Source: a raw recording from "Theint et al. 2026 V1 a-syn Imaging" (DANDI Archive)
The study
Lewy body dementias involve alpha-synuclein aggregates in cortical neurons and impaired visual perception. Thy1-jRGECO1a mice were injected in primary visual cortex (V1) with alpha-synuclein pre-formed fibrils, which seed aggregates, or a control solution, then imaged awake through a cranial window over the following months.

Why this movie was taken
It is one of many recordings of spontaneous and visually evoked activity; nobody chose it for what it shows. Awake, head-fixed mouse, upper layers of V1, 4 months after injection; fibrils or control is not stated. jRGECO1a brightens when neurons and their processes fire; it does not report aggregates. Left: fluorescence. Right: the same field as dF/F against each pixel's 30th percentile in the clip, 0% black to +89% white; faint flickering grain is photon noise. Gratings in one of 8 directions were shown to the opposite eye for 1 s, with 3 s gray between; onsets and directions are not in the file. Excerpt of 59.6 s, 150 frames 0.4 s apart, each averaging 4 raw frames, rigidly aligned and smoothed; motion in depth remains, bleaching uncorrected. Pixels 1.1 µm.

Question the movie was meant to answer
Which neurons and processes change in activity while gratings are shown, when, and how strongly?

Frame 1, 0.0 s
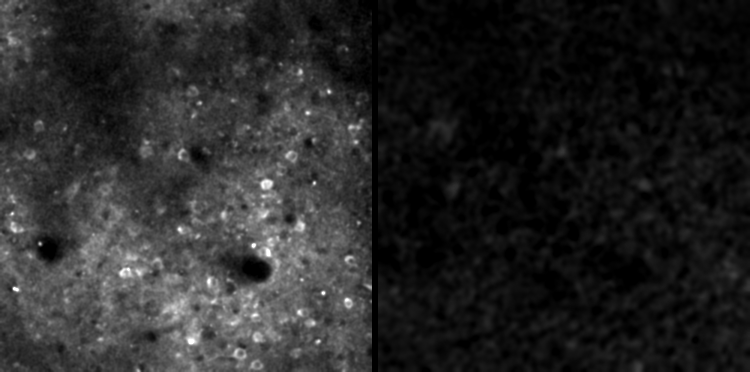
Layer 2/3 of this visual cortex looks close to rest as the excerpt opens: almost no cell or process stands above its own baseline in the dF/F map, and only a few small, dim patches, perhaps 10-20%, hint at weak or fading activity in single cells or bits of neuropil.

The labelled cells are probably mostly pyramidal neurons, since Thy1 favours them. Their somata appear as rings about 10 µm wide because jRGECO1a fills the cytoplasm and is largely excluded from the nucleus. Between them lies a glowing felt of dendrites and axons, the neuropil. Small bright dots may be processes cut end-on or the lysosomal accumulations known for this indicator; they cannot be read as synuclein. The round black holes are probably vessels diving through the plane, and the broad dim areas probably lie under surface vessels.

When a neuron fires, calcium enters through voltage-gated channels, binds the sensor and brightens it, then is pumped out. In Thy1-jRGECO1a mice the signal halves in roughly 110-180 ms after grating responses [PMC6181368], so a cell that stops firing should lose most of it within one 0.4 s step. In mouse V1, each grating typically drives a sparse set of neurons tuned to its direction, while running and arousal change activity across the network. The experiment asks whether seeded aggregates alter this, but here treatment and stimulus times are unknown.

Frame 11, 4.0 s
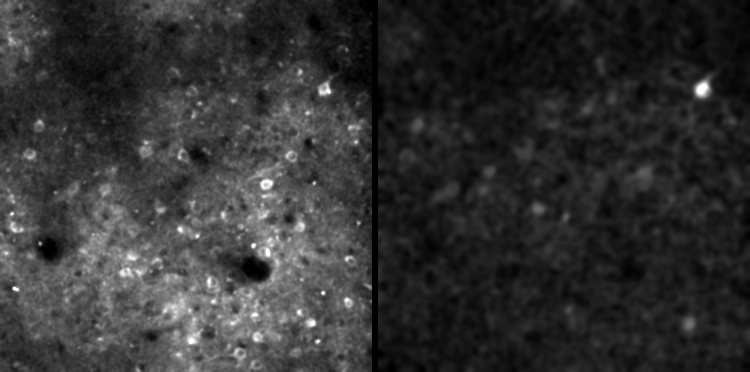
Two neurons fire strongly one after the other, far apart in the tissue. A ringed cell bordering one dim, vessel-shaded area jumps to nearly the top of the dF/F scale, about 89%, at 3.6 s and loses more than half of that by 4.0 s, as a short burst would. A neuron at the edge of another shaded area then fires between 3.6 and 4.0 s, probably in a burst of spikes: its soma, barely visible at rest, goes from baseline to the top of the scale. A thin process leaving this soma brightens with it, so calcium is rising there too. This is probably a proximal dendrite invaded by back-propagating spikes. Motion in depth is unlikely to explain so large a change in single cells.

At 4.0 s the neuropil also lifts faintly across much of the field, by about 5%, and several scattered somata rise weakly. A shared input, such as a grating or a shift in arousal, could do this, but without stimulus times one frame cannot tell them apart. The resting cells keep the same fine pattern through the lift, so depth motion is a weaker explanation. Before 3.6 s, activity was only brief, weak to moderate patches in changing places, consistent with sparse spontaneous firing.

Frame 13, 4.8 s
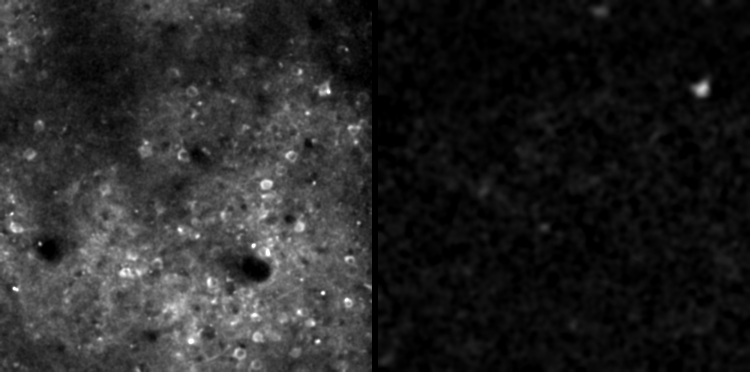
The bursting neuron kept firing until about 4.4 s and then slowed. Its soma is still at the top of the dF/F scale at 4.4 s, then falls to roughly 70% of it by 4.8 s. In the fluorescence it keeps about half of its 4.4 s rise. In Thy1-jRGECO1a mice the signal halves in about 110-180 ms [PMC6181368], so a cell that fell silent at 4.4 s should have lost more than that; a few late spikes are likely. The process leaving the soma, clear at 4.4 s, has nearly faded by 4.8 s, keeping about a third of its rise. A thin dendrite with more membrane per volume may clear calcium faster, though the difference is small and a slight depth shift could also hide it.

The faint lift in the neuropil weakens at 4.4 s and is gone by 4.8 s, along with most of the weak somatic signals. The shared activity was therefore brief and outlasted by this one cell's signal. A short common input would do this, and so fast a drop is within reach of this indicator.

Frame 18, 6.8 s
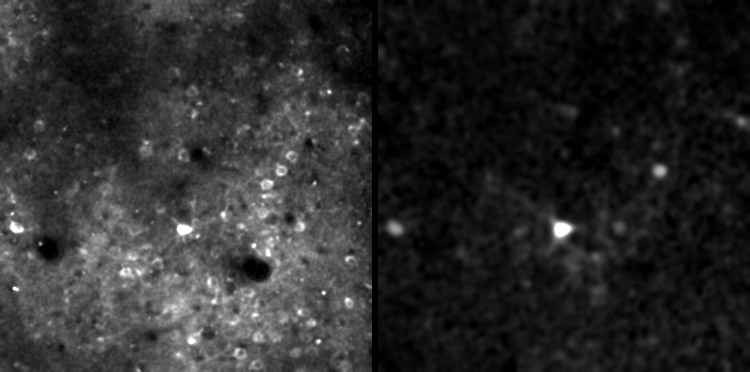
Firing now passes between single neurons in turn rather than rising across the field. The first bursting cell falls to roughly a quarter of the dF/F scale by 5.2 s and is gone by 5.6 s, supporting decay without much late spiking. A neuron beside a diving vessel then jumps near the top of the scale at 5.6 s. It stays high through 6.4 s, which probably needs repeated spikes, and drops to about half by 6.8 s.

As it fades, a central neuron begins at 6.4 s and saturates at 6.8 s. Thin processes brighten around its angular soma, consistent with a pyramidal cell whose dendrites are invaded by back-propagating spikes; the diffuse patch nearby may be more of its dendrites or other neuropil. A third soma climbs more slowly from 6.0 s, probably as calcium from successive spikes sums.

Onsets spread over about a second could reflect different response timing to one grating, or independent spontaneous firing.

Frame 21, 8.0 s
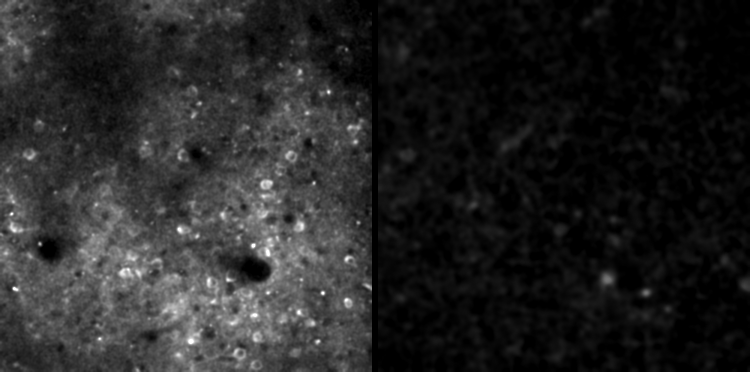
The firing sequence ends, and the cortex returns close to baseline by 8.0 s as the active neurons clear their calcium. The central neuron stays near the top of the dF/F scale at 7.2 s, then falls to about a third at 7.6 s and is almost gone at 8.0 s, so its spiking probably slowed or stopped by about 7.2 s. Its processes and the diffuse patch nearby fade by 7.2 s while the soma is still bright. Faster clearance in thin dendrites could do this, but the soma sits at the display limit at 6.8 and 7.2 s, so its own early fall would not show. The slow-rising third soma and the cell beside the vessel are also gone by 7.6 s.

At 8.0 s a soma-sized spot and a smaller one, perhaps a process, rise moderately beside the large vessel, too recently to classify.

Gratings start every 4 s, so the bursts beginning between 3.6 and 4.0 s and near 5.6 s cannot both be prompt onset responses; at least one is probably spontaneous, delayed or an offset response.

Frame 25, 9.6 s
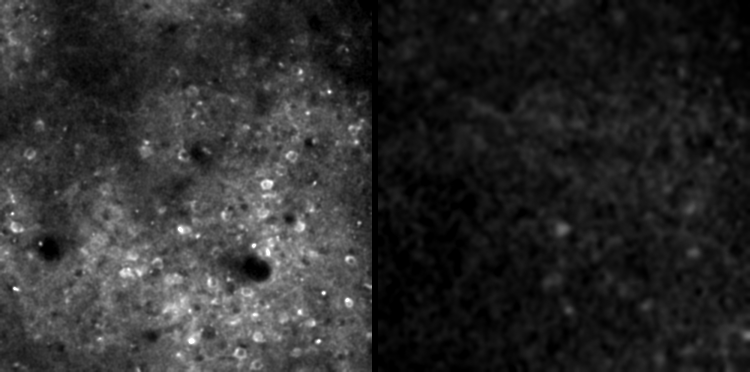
Activity stays sparse and weaker than the earlier bursts, with single somata taking turns at about half the dF/F scale or less. This probably means a few spikes per cell. The soma beside the large vessel dims by 8.4 s and is gone by 8.8 s, so it was a brief event; its smaller companion is already gone at 8.4 s. A neuron far from it, near the opposite side of the field, rises at 8.4 s and is nearly gone by 8.8 s. Another soma climbs from 8.8 to 9.2 s, then fades. The central neuron that burst at 6.4-7.2 s becomes active again, weakly at 9.2 s and at about 40% of the scale at 9.6 s.

At 9.6 s the neuropil lifts faintly across much of the tissue, a thin process shows near the shaded area, a cell at the field's margin nears half the scale, and two more somata rise weakly. Shared input or arousal could cause this. The resting cells keep their fine pattern from 9.2 to 9.6 s, so a depth shift is less likely. It comes about 5.6 s after the lift at 4.0 s, so the two do not fit prompt onset responses repeating every 4 s.

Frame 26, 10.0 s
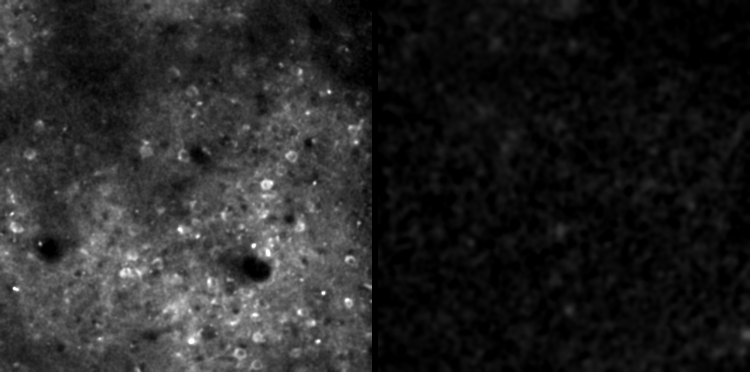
The cortex falls back close to rest by 10.0 s, so the shared lift at 9.6 s lasted only about one frame. The neuropil darkens across the whole field and the thin process near the shaded area disappears with it. The two weakly raised somata are almost gone. The central neuron, active since 9.2 s, drops from about 40% to 20% of the dF/F scale, and a cell at the field's edge keeps part of its signal.

The central neuron only halves in 0.4 s, slower than its fall after 7.2 s, so it may still have fired a little. The other somata, which lost almost everything, probably just stopped. The neuropil could have lost its signal the same way after a brief volley of input. The fine pattern of resting cells holds steady through the rise and the fall, which speaks against a depth shift, but a single brief lift without stimulus times is still weak evidence for a grating response. No new neuron clearly starts firing here.

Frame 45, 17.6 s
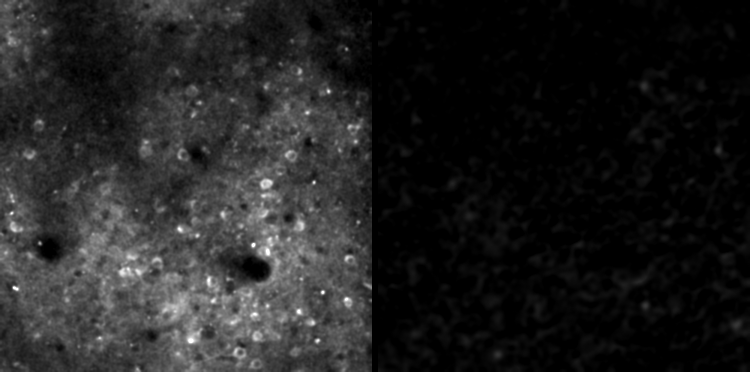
Layer 2/3 keeps passing activity among a few neurons, with one long burst and a small cluster of moderate responders. One soma rises to about a third of the dF/F scale at 11.2 s, and a different one exceeds half at 12.0-12.4 s with a weaker neighbour, before near quiet at 13.6 s.

At 14.0 s a neuron at the border of the shaded area goes from baseline to near the top of the scale. It dips at 14.8 s, returns to the top at 15.2 s and still holds roughly 40% at 16.4 s. Firing that stopped would clear within a frame or so, so this cell probably kept spiking for about two seconds, with at least two bursts. Thin processes light at its poles, probably dendrites. It lies almost 300 µm from the cell that fired at 4.0-4.8 s, so it is a different neuron. A second soma in the shaded area exceeds half the scale at 15.6 s.

Three other somata are raised at 16.4 s, including the one active at 11.2 s. Common input or coincidence could explain this.

By 16.8 s the long burst has cleared, and at 17.6 s the field is dark. A faintly ringed cell in the shaded corner also drops from view and the resting cells shift slightly near 17.6 s, so a movement may hide residual activity.

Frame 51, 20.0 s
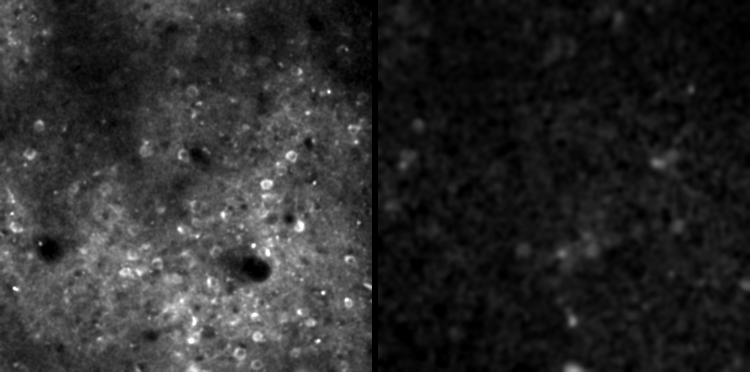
Firing resumes in a few neurons in turn. At 18.0 s the angular soma bordering the shaded area that burst at 14.0-16.4 s, now a repeat burster, rises to about half the dF/F scale and stays there to 18.8 s. A plateau that long probably needs continued spiking. Its thin process shows faintly again, as fresh spikes would produce, and the cell is nearly at baseline by 19.2 s. The central neuron brightens more weakly at 18.8 s.

The ringed neuron that burst at 3.6 s rises moderately at 18.0 s, then reaches about 80% of the scale at 19.6 s and falls to about a quarter by 20.0 s. That suggests two brief events, the second probably a short burst, followed by this indicator's normal fast clearance.

At 20.0 s several somata and nearby patches rise together over a faint neuropil lift, with one brighter cell at the margin. This lift comes 16 s after that at 4.0 s, which fits the 4 s grating cycle, but the 9.6 s lift does not, so shared arousal remains possible.

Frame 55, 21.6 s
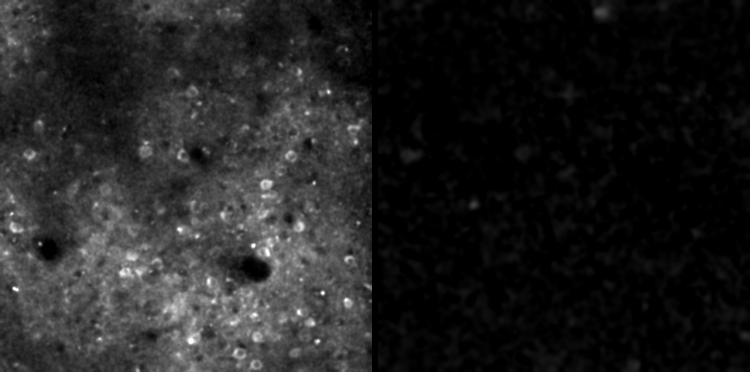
The shared rise ends by 20.4 s and layer 2/3 returns to scattered firing, mostly at half the dF/F scale or less. The clustered somata and the brighter marginal cell lose most of their signal within one frame. With an indicator that halves in about 110-180 ms in these mice [PMC6181368], this is ordinary clearance: the cells probably stopped together after a brief shared event.

One ringed neuron beside the shaded area behaves differently. It is faint at 20.0 s, but holds roughly a third of the scale from 20.4 to 21.2 s with a thin process dimly lit, which suggests continued low-rate spiking. Meanwhile a small soma near the field's edge is active at 20.4-20.8 s, a neighbouring spot at 20.8-21.2 s, and the neuron that fired at 4.0-4.8 s shows a brief moderate event at 20.8 s. One marginal cell is up at 20.8-21.2 s, and another exceeds half the scale only at 21.2 s.

At 21.6 s almost everything darkens together, including the neuropil and the newly bright cell. The resting cells barely change their fine pattern across this step, so a short pause in firing explains it better than a depth shift, though silence in one frame does not show how the pause arose.

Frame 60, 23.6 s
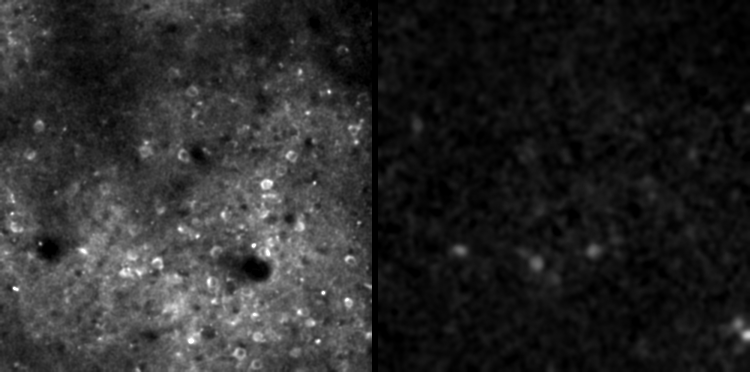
Layer 2/3 leaves its dark phase by recruiting neurons one after another. At 22.0 s only two soma-free, dot-like spots brighten, with one lingering at 22.4 s. These are probably processes cut end-on, or stationary puncta shifted into focus.

By 22.8 s the ringed neuron bordering the shaded area, active at 3.6 and 19.6 s, jumps to well over half the dF/F scale, probably from a short burst. It keeps about half at 23.2 s, so it probably fired a little longer, and is down to a quarter at 23.6 s. A soma near the large vessel rises with it but stays at a moderate level to 23.6 s, so it probably kept spiking. One neighbour peaks at 23.2 s, and a different one about two cell widths away at 23.6 s, while a cell at the field's edge nears saturation.

The neuropil brightens stepwise from 22.8 s and peaks at 23.6 s. A rise over three frames makes shared input somewhat likelier than in the one-frame lifts. Its peak comes 3.6 s after that of the 20.0 s lift, close to the 4 s grating interval given 0.4 s frames, so both could follow gratings, though two lifts alone prove little.

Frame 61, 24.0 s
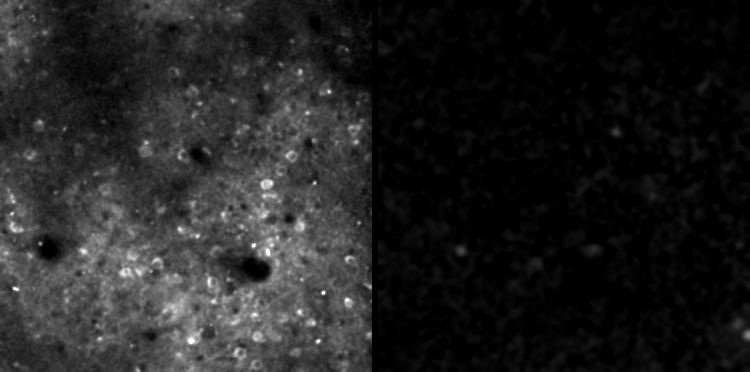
The active neurons clear their calcium, and layer 2/3 drops back toward rest without a strong new responder. Near the large vessel, the two brightest somata fall from about 40% of the dF/F scale to below a fifth. A third, farther away, loses less, so it may have spiked slightly longer. The cell at the field's edge leaves saturation but stays brightest, as expected after the strongest event.

These falls fit ordinary clearance once spiking slows. The neuropil darkens everywhere in the same frame, ending its three-frame lift. The resting cells keep their fine pattern across this step, so a depth shift is not needed: the neuropil probably lost its calcium as the input ended. A small dot that brightens far from these cells, and a barely visible thin process, may be neurites with fresh calcium.

The lift thus peaked at 23.6 s and was over by 24.0 s, as the 20.0 s lift had weakened by 20.4 s. The pair fits the grating interval to within about a frame, but the 9.6 s lift does not, and directions differ between trials.

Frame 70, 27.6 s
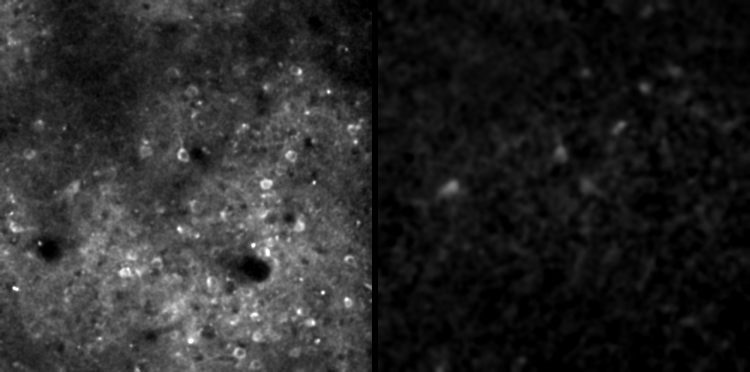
Layer 2/3 keeps moving activity between single neurons, and two of them show it spreading into their dendrites. A neuron bordering the upper shaded area starts weakly at 24.8 s, rises well past half the dF/F scale at 25.2 s, and falls to roughly a quarter by 25.6 s, as a brief burst followed by clearance would. At 26.4 s a cell near a diving vessel brightens together with thin branches radiating from its soma. With a neuronal indicator, these are probably dendrites invaded by back-propagating spikes. Little remains by 27.2 s.

At 27.6 s, several somata rise within one frame. One at the edge of the shade reaches about half the scale, perhaps the repeat burster. Another, beside a central vessel, lights a thin process that may be its apical dendrite.

Neuropil lifts accompany the 25.2 and 27.6 s events. At 2.4 s apart, both cannot be prompt grating-onset responses. Shared input or arousal is possible, but depth motion could contribute.

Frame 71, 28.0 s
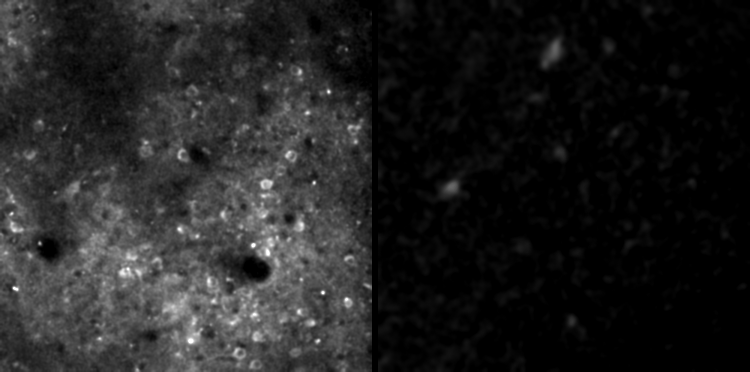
Layer 2/3 hands activity from one small set of neurons to another while its shared lift ends. The cell at the shade's edge clears slowest, slipping only from about half to 40% of the dF/F scale, so it probably kept spiking. The neuron beside the central vessel loses roughly half its signal and its thin process disappears first, again fitting faster dendritic clearance. Its neighbour with an oblique process is almost gone.

Meanwhile an elongated structure bordering the upper shade rises to about a third of the scale. It is longer than a soma, so it is probably a cell body with a proximal dendrite, or a thick dendrite. A spot beside it and a small soma far below rise more weakly. These gains run against the field-wide neuropil darkening, so fresh calcium is likelier than depth motion alone, which may have hastened the other falls.

The lifts at 23.6 and 27.6 s both end one frame later, 4 s apart, which fits the grating cycle, but two cases are weak evidence.

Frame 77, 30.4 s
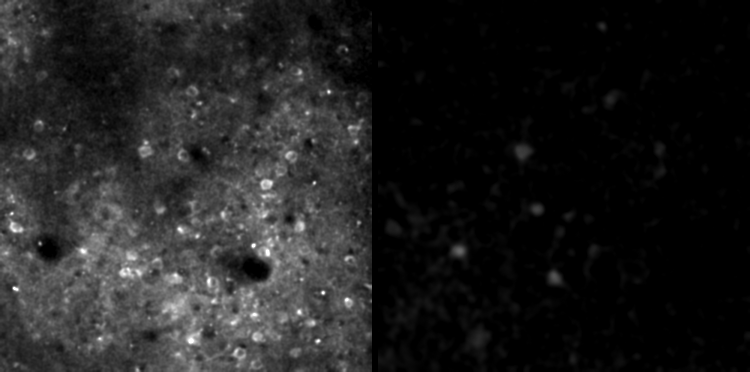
Layer 2/3 moves from leftover activity through near quiet into a new staggered round of firing. The neuron beside the central vessel brightens again at 28.4 s, roughly doubling to about 40% of the dF/F scale, so it probably spiked again. It is almost gone at 28.8 s, when the whole field is dark.

At 29.2 s four separated somata rise, including the repeat burster at the shade's edge. The brightest fades over 29.6-30.0 s, like ordinary clearance. A more central soma instead climbs for three frames, reaches about three quarters of the scale at 30.0 s and drops to a quarter at 30.4 s. It probably summed calcium from a longer burst, then stopped. Three other somata are then moderately raised, so firing moves on.

The neuropil brightens and darkens on alternate frames from 28.4 s, and the burster vanishes at 29.6 s and faintly returns at 30.0 s in step. The resting cells shift slightly at 28.4 and 30.0 s but hold still between, while the alternation continues, so movement cannot explain all of it. Brief volleys of shared input could, since this indicator clears within a frame. The central soma's climb continues through the 29.6 s dip, so its calcium rise is probably real.

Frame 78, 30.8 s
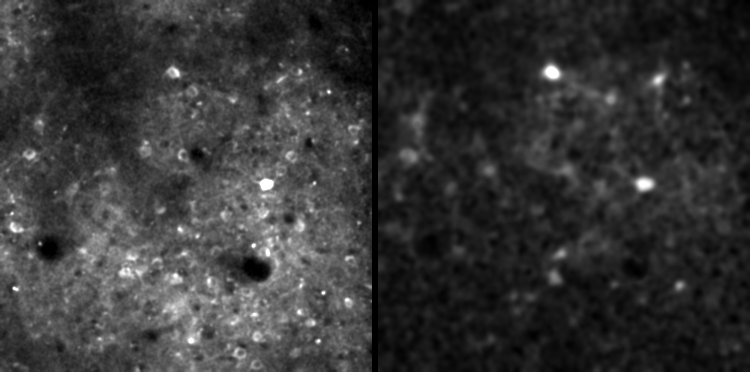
Layer 2/3 moves abruptly from the fading round of firing to a new one, in which two widely separated neurons probably burst almost together. Neither soma stood out at 30.4 s, yet one bordering the upper shade and one about 160 µm away in the brighter tissue both reach the top of the dF/F scale within one frame. The first lies almost 170 µm from the repeat burster, so it is a different neuron. The second cell's dim ring becomes a bright, filled polygon, more than the rest of the field gains, so new calcium is the main cause.

An elongated body in the upper tissue also rises to about 90% of the scale with a thin process below it, probably a dendrite. A faint strand leads away from the shade-border cell. Meanwhile, the soma that peaked at 30.0 s is nearly lost in the background.

The neuropil lifts across the field, by about 11% dF/F, the strongest lift so far, while the diving vessels gain only 2-3%. Tissue calcium therefore rose, probably through shared input or arousal. It comes 3.2 s after the 27.6 s lift, a little early for the next grating cycle, and the preceding frame was unusually dark, which sharpens the step.

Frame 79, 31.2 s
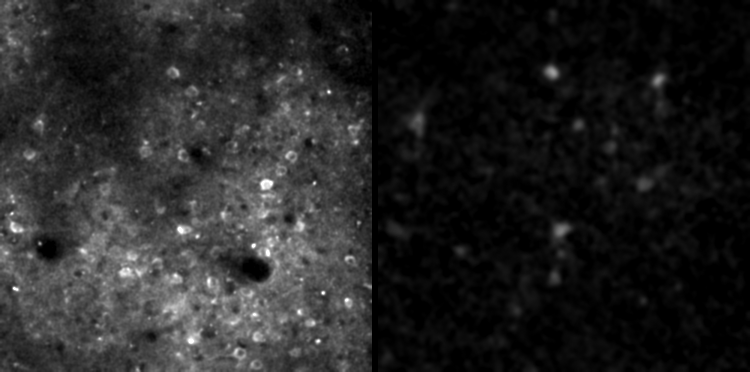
Layer 2/3 passes from the paired burst to another neuron, while most active cells clear calcium. The triangular central neuron, which burst at 6.4-7.2 s, rises from background to roughly half the dF/F scale within one frame, and its ring fills in. The neuropil darkens around it, so new spikes are the likeliest cause. A smaller soma in the upper tissue also rises, but weakly.

The two bursting cells diverge. The shade-border neuron keeps about 60% of the scale, whereas its partner falls to about 30%. The partner probably stopped spiking sooner, though saturation hides their peaks. The strand near the shade-border cell vanishes, as expected if thin neurites clear faster, although it was so faint that a normal fall could also hide it. A soma with a process at the opposite side keeps about three quarters of its signal, so it probably kept spiking.

The lift ends 3.2 s after the one that ended at 28.0 s, a looser fit to the 4 s spacing of the previous two endings.

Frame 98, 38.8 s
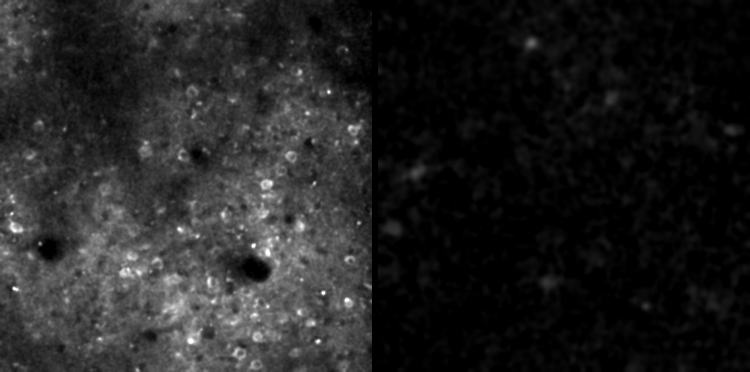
Layer 2/3 clears the previous round of calcium, then fires in a loose sequence of strong single-cell events between 34.0 and 37.2 s. The burst cells are at baseline by 32.0 s. At 33.6 s a small cluster at the field's margin, beside a diving vessel, rises moderately while the rest stays dark, which favours local spiking.

At 34.0 s the repeat burster reaches about three quarters of the dF/F scale and is down to a third one frame later, probably after a short burst. By 34.8 s the field is dark. At 35.6 s a neuron beside the vessel, the one that burst at 5.6-6.4 s, saturates, a soma in the shade reaches about three quarters of the scale, and the neuropil lifts for two frames. Both cells lose half or more by 36.0 s, as two others rise to about 70%; one of these holds 60% at 36.4 s and so probably kept spiking. At 36.4 s another source lights with thin branches radiating from it. These are probably dendrites invaded by back-propagating spikes, though it could be the branch point of a deeper cell's apical dendrite.

A last spot exceeds half the scale at 37.2 s alone, and all is dark at 37.6 s. At 38.8 s only weak signals return. The 35.6 s lift comes 4.8 s after that at 30.8 s, so the lifts keep no strict grating rhythm.

